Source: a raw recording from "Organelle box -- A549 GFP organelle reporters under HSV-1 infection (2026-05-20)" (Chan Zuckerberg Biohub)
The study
Live A549 human lung adenocarcinoma cells, each well carrying one GFP-tagged organelle marker, were left uninfected or given mCherry-tagged herpes simplex virus 1 (HSV-1) at MOI 3 and filmed on a spinning-disk confocal.

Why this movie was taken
It is one of 16 fields from infected well B2 with the GOLGA2 marker; 9 uninfected fields come from well A2. The collection records organelles, cell shape, nuclei and viral signal together over time; this field was not chosen for what it shows. Four panels show one field: top left, GFP-GOLGA2 (Golgi apparatus), maximum projection that may not span the whole cell depth; top right, label-free phase reconstructed from brightfield, one plane; bottom left, virus mCherry, which fills infected cells, one plane; bottom right, Hoechst (DNA), one plane. There are 8 frames, at 0, 3, 6, 9, 12, 15, 18 and 21 h after virus addition; 0.349 µm per pixel. Cells can move, divide or detach unseen between frames. Fluorescence is reduced in size, with gamma 0.7 and fixed contrast; bright parts can saturate. Bleaching, drift and focus are uncorrected. Fields of one well may overlap and are not independent replicates.

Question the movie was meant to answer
Do the Golgi marker, cell shape, nuclei and viral mCherry signal change over 21 h after virus addition, and if so when and in which cells?

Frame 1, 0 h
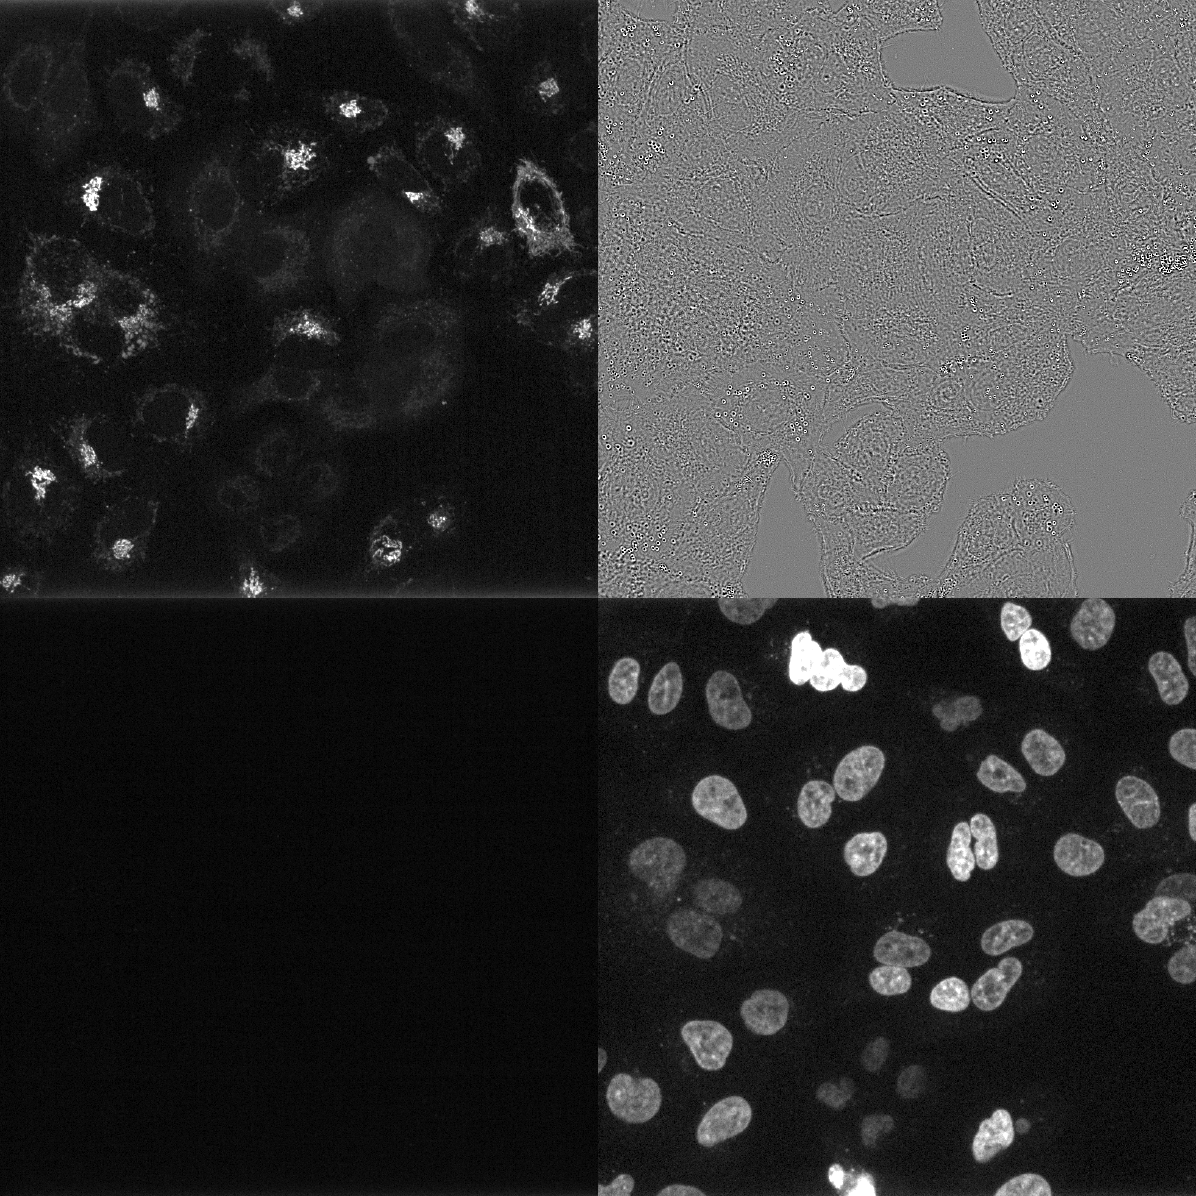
These A549 lung carcinoma cells still look uninfected, forming a flat, largely continuous epithelial sheet with a few bare gaps, intact nuclei and no mCherry above background. That fits time zero, since even virus that has entered would need hours to express detectable reporter.

GOLGA2 (GM130) is a matrix protein of the cis-Golgi that helps tether incoming vesicles and link stacks into a ribbon, which microtubules and dynein normally gather near the centrosome. Many cells here hold such a compact cluster against one side of the nucleus. The baseline is uneven, though: around three closely packed nuclei, probably one multinucleate cell, Golgi elements are spread widely, one cell has strong marker throughout its perinuclear cytoplasm, and several express little, so scattered signal alone will not prove infection.

Most nuclei are smooth ovals with textured chromatin. A few overlapping ones stain far more brightly but keep smooth outlines, so a higher DNA or dye content explains them at least as well as death.

In other work, HSV-1 capsids travel along microtubules to the nucleus, viral DNA replication compartments displace host chromatin, and new capsids acquire envelopes at trans-Golgi or endosomal membranes, often while the Golgi fragments. At MOI 3, most cells should receive infectious virus, so the movie tests whether Golgi, nuclear and shape changes follow viral expression cell by cell.

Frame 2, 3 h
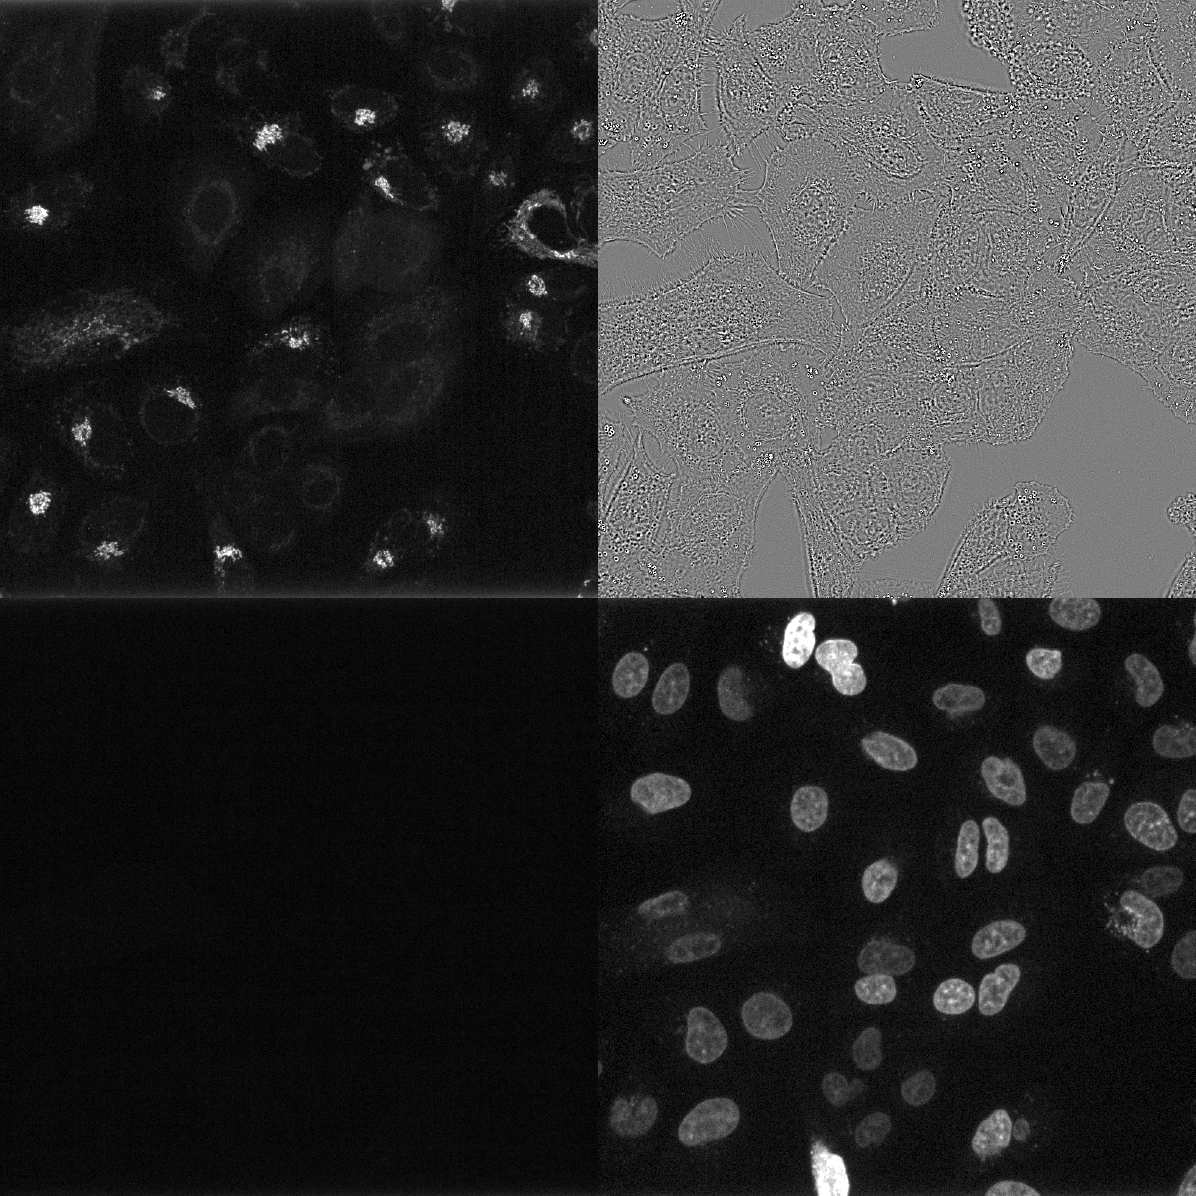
The cells are pulling apart and repositioning just as the first trace of viral reporter appears. On one side the sheet has opened into a gap, and a cell at its edge carries fine, spiky projections that are probably retraction fibres, left where adhesions held as the margin withdrew. Cells in three uninfected fields of a separate well instead cover more of the dish over these 3 h, which favours an early response to virus over ordinary motility, although wells can differ.

The spread-Golgi cell is already faintly mCherry-positive, only slightly above its surroundings, while nearly all other cells remain at background. Viral entry and immediate-early transcription may be under way in those without enough reporter to detect. Most cells keep a compact juxtanuclear GOLGA2 cluster, so microtubule-based Golgi gathering appears intact. The spread-Golgi cell now has a distinct, elongated outline, two narrowed nuclei in the imaged plane and Golgi elements drawn out along its axis, probably because its already dispersed Golgi is being stretched.

The brightest upper nuclei have separated and show smooth outlines with internal texture, as expected of living cells. Other nuclei show no clear chromatin margination.

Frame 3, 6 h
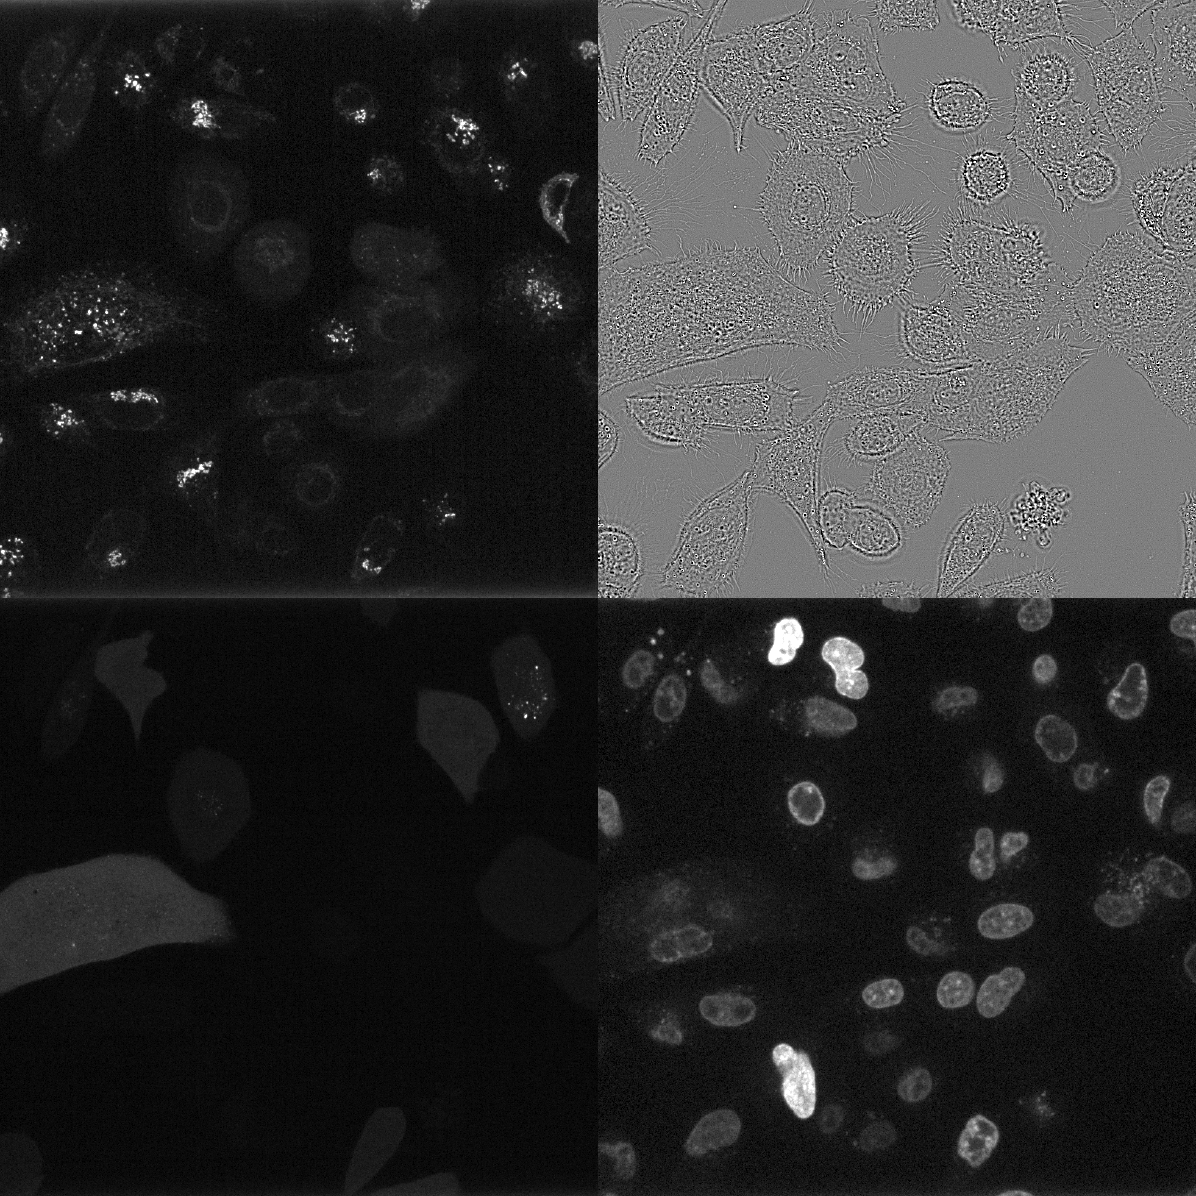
Viral gene expression rises clearly in a subset of cells, and host chromatin is being reorganised in several of them. mCherry fills the large spread-Golgi cell, the earliest to express, and, more weakly, several others. In at least three positive cells, Hoechst that was textured at 3 h now forms a rim around a dim interior, as expected if replication compartments push chromatin outward; in other work this margination grows as the compartments expand (PMC6832731). Two also contain mCherry puncta over or near the nucleus, possibly viral protein assemblies.

Golgi ribbons are loosening. GOLGA2 breaks into separate spots in positive cells, including the large one, where faint dispersed elements become discrete bright puncta. Some cells with only trace mCherry scatter similarly, so Golgi opening can begin near the reporter's detection limit. In other work, viral ICP0 takes apart host microtubules (PMC2882321), which could release the ribbon, but microtubules are not labelled here.

The 3 h gap now looks like the start of widespread retraction, which uninfected fields do not show: cells round up, trailing fibres, and one has blebbed and fragmented, with broken DNA, probably apoptotically. Several of the roundest lack mCherry, while the large positive cell stays spread, so shape change does not simply follow reporter level.

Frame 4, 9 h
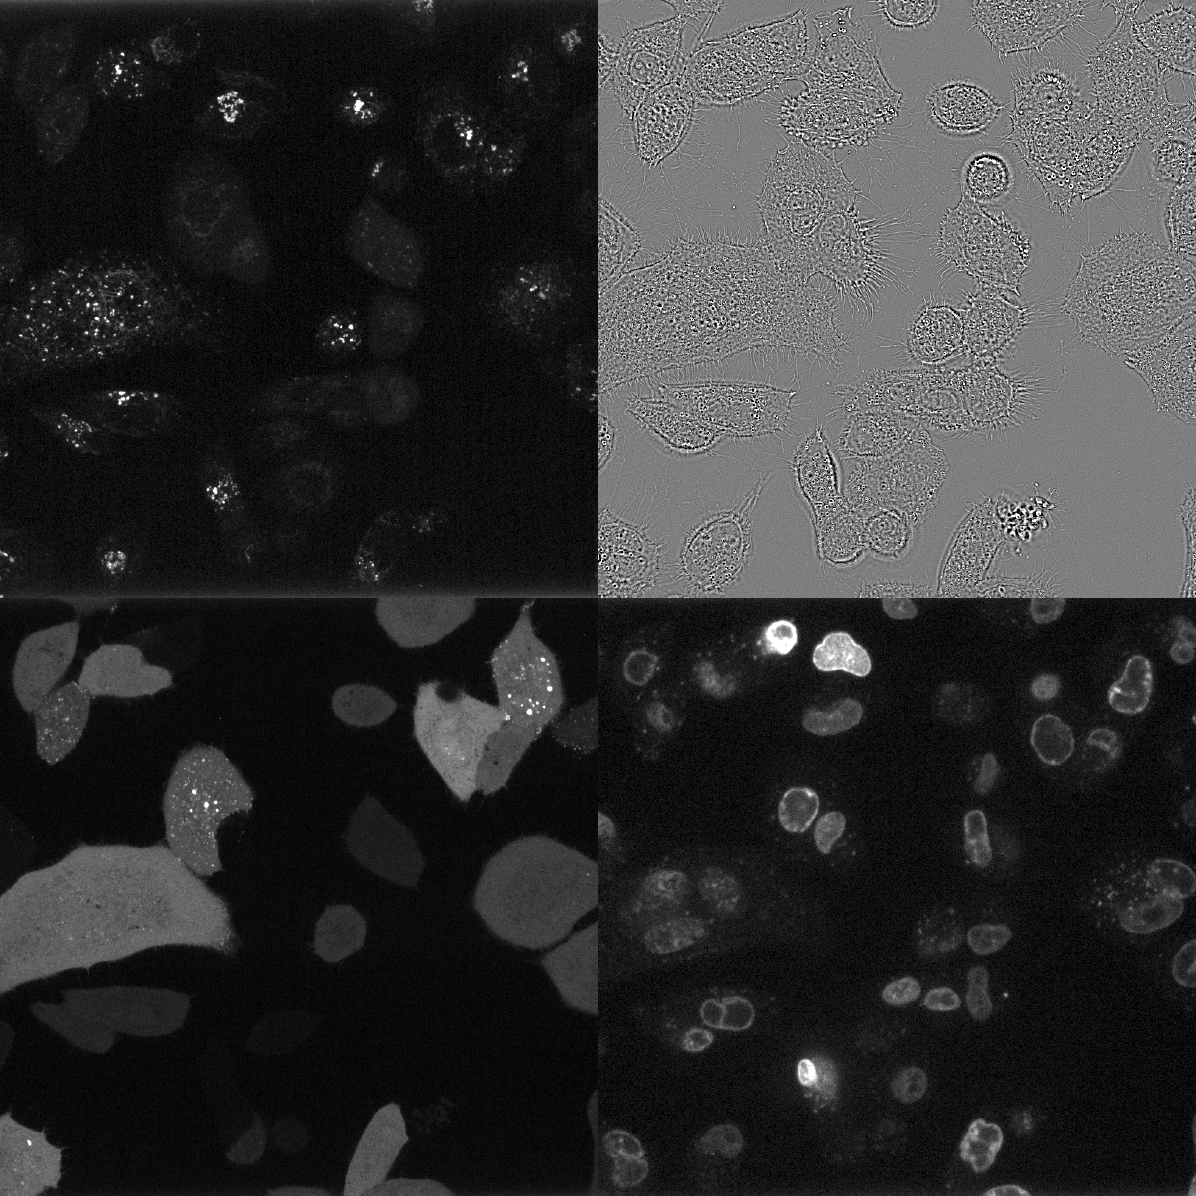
Viral expression spreads to most cells over this interval, but asynchronously: neighbours differ sharply in mCherry, and a dark cell that stood apart at 6 h now presses into a bright one without taking up its signal, so there is no sign of cell fusion. One round cell that lacked mCherry at 6 h is now positive, which favours delayed expression there; the tightly rounded cell beside it remains dark. In other work, onset of expression after a standard HSV-1 inoculation also differed by more than 3 h between cells (PMC5671993).

More nuclei now have a Hoechst rim around a dim interior, including a weakly positive cell whose chromatin was textured at 6 h, consistent with growing replication compartments. mCherry puncta have multiplied and enlarged in several cells, perhaps as viral protein assemblies or labelled membranes. The large cell again shows all three of the nuclei seen at 0 h.

GOLGA2 clusters open further in several positive cells. The newly positive round cell still has a dense juxtanuclear cluster, but pieces have begun to break away from it. In a nearly mCherry-negative cell, the ribbon breaks into puncta as its bright nucleus appears small and ring-like. That could be condensation, or the plane may catch only the edge of a nucleus that has moved; another bright nucleus looks the same way.

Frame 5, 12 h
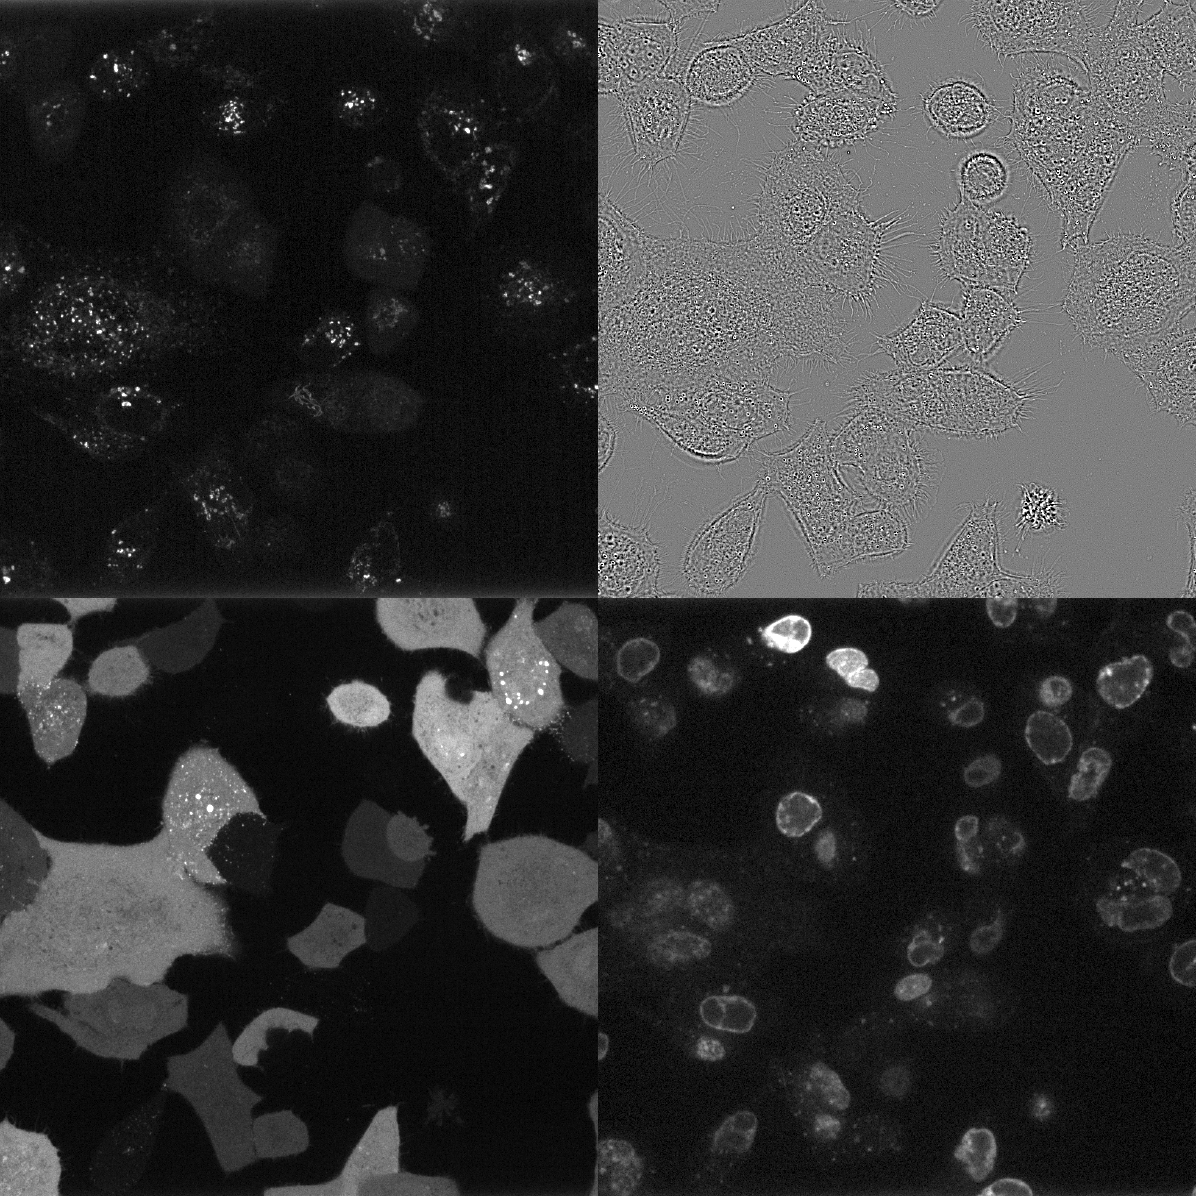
Viral expression reaches later-starting cells while earlier ones continue producing reporter. The cell that indented a bright neighbour turns faintly positive yet keeps its border. Two other neighbours, separated by mCherry level at 9 h, are now almost equally bright, with a faint border still traceable between them, so the dimmer one has probably caught up rather than fused.

The round cell beside the tightly rounded one brightens strongly, its chromatin now forms a rim around a dim interior, and its GOLGA2 cluster opens further into separate bright pieces gathered on one side. Replication and Golgi opening therefore probably overlap in this cell. The multinucleate cell brightens comparatively little and retains scattered Golgi elements. The tightly rounded cell is still essentially dark.

Retraction is partly reversible: a round positive cell has become angular and flatter, with scattered GOLGA2. Where a bright nucleus looked shrunken at 9 h, there is now a spread, mCherry-positive cell with dispersed Golgi and a larger, textured nucleus, which argues against that cell having died, though the bright body could have been a separate cell that left.

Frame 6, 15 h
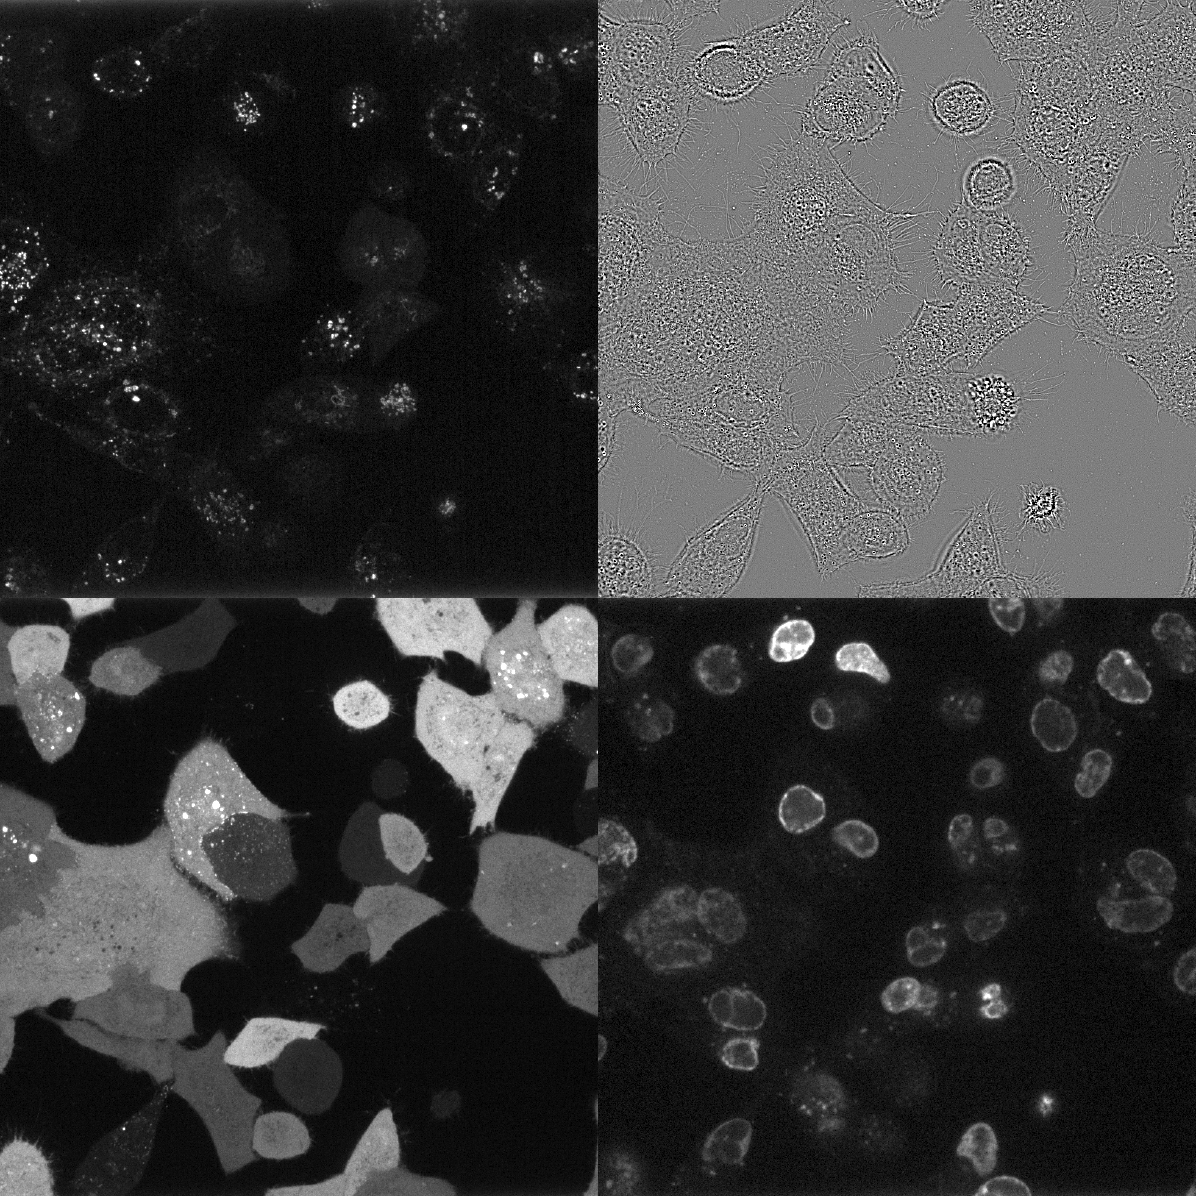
Late-starting cells now move into productive expression, some quickly. The dimmer of two touching cells overtakes its neighbour in mCherry within this interval, so onset time and synthesis rate both vary. The long-dark, tightly rounded cell becomes faintly positive, as does the cell that indented a crescent-shaped neighbour, so earlier darkness there probably meant delay rather than escape. The late cell beside the punctate one also brightens, gains mCherry puncta and develops a Hoechst rim, probably marking replication compartments; its sharp border still argues against fusion.

The round, strongly expressing cell stays rounded while its GOLGA2 pieces spread further apart, not yet reaching the whole cell, so its Golgi is coming apart gradually as viral product accumulates. It now shows small mCherry-free holes, as the large multinucleate cell does, possibly vacuoles.

Death also appears without detectable reporter: at one end of an mCherry-dark elongated cell sits a blebbed body with bright, fragmented DNA and clumped GOLGA2, consistent with apoptosis. Two intact nuclei remain where three lay at 9 h, so this is probably a separate member of that group, and the cause could be undetected infection, bystander stress or ordinary turnover.

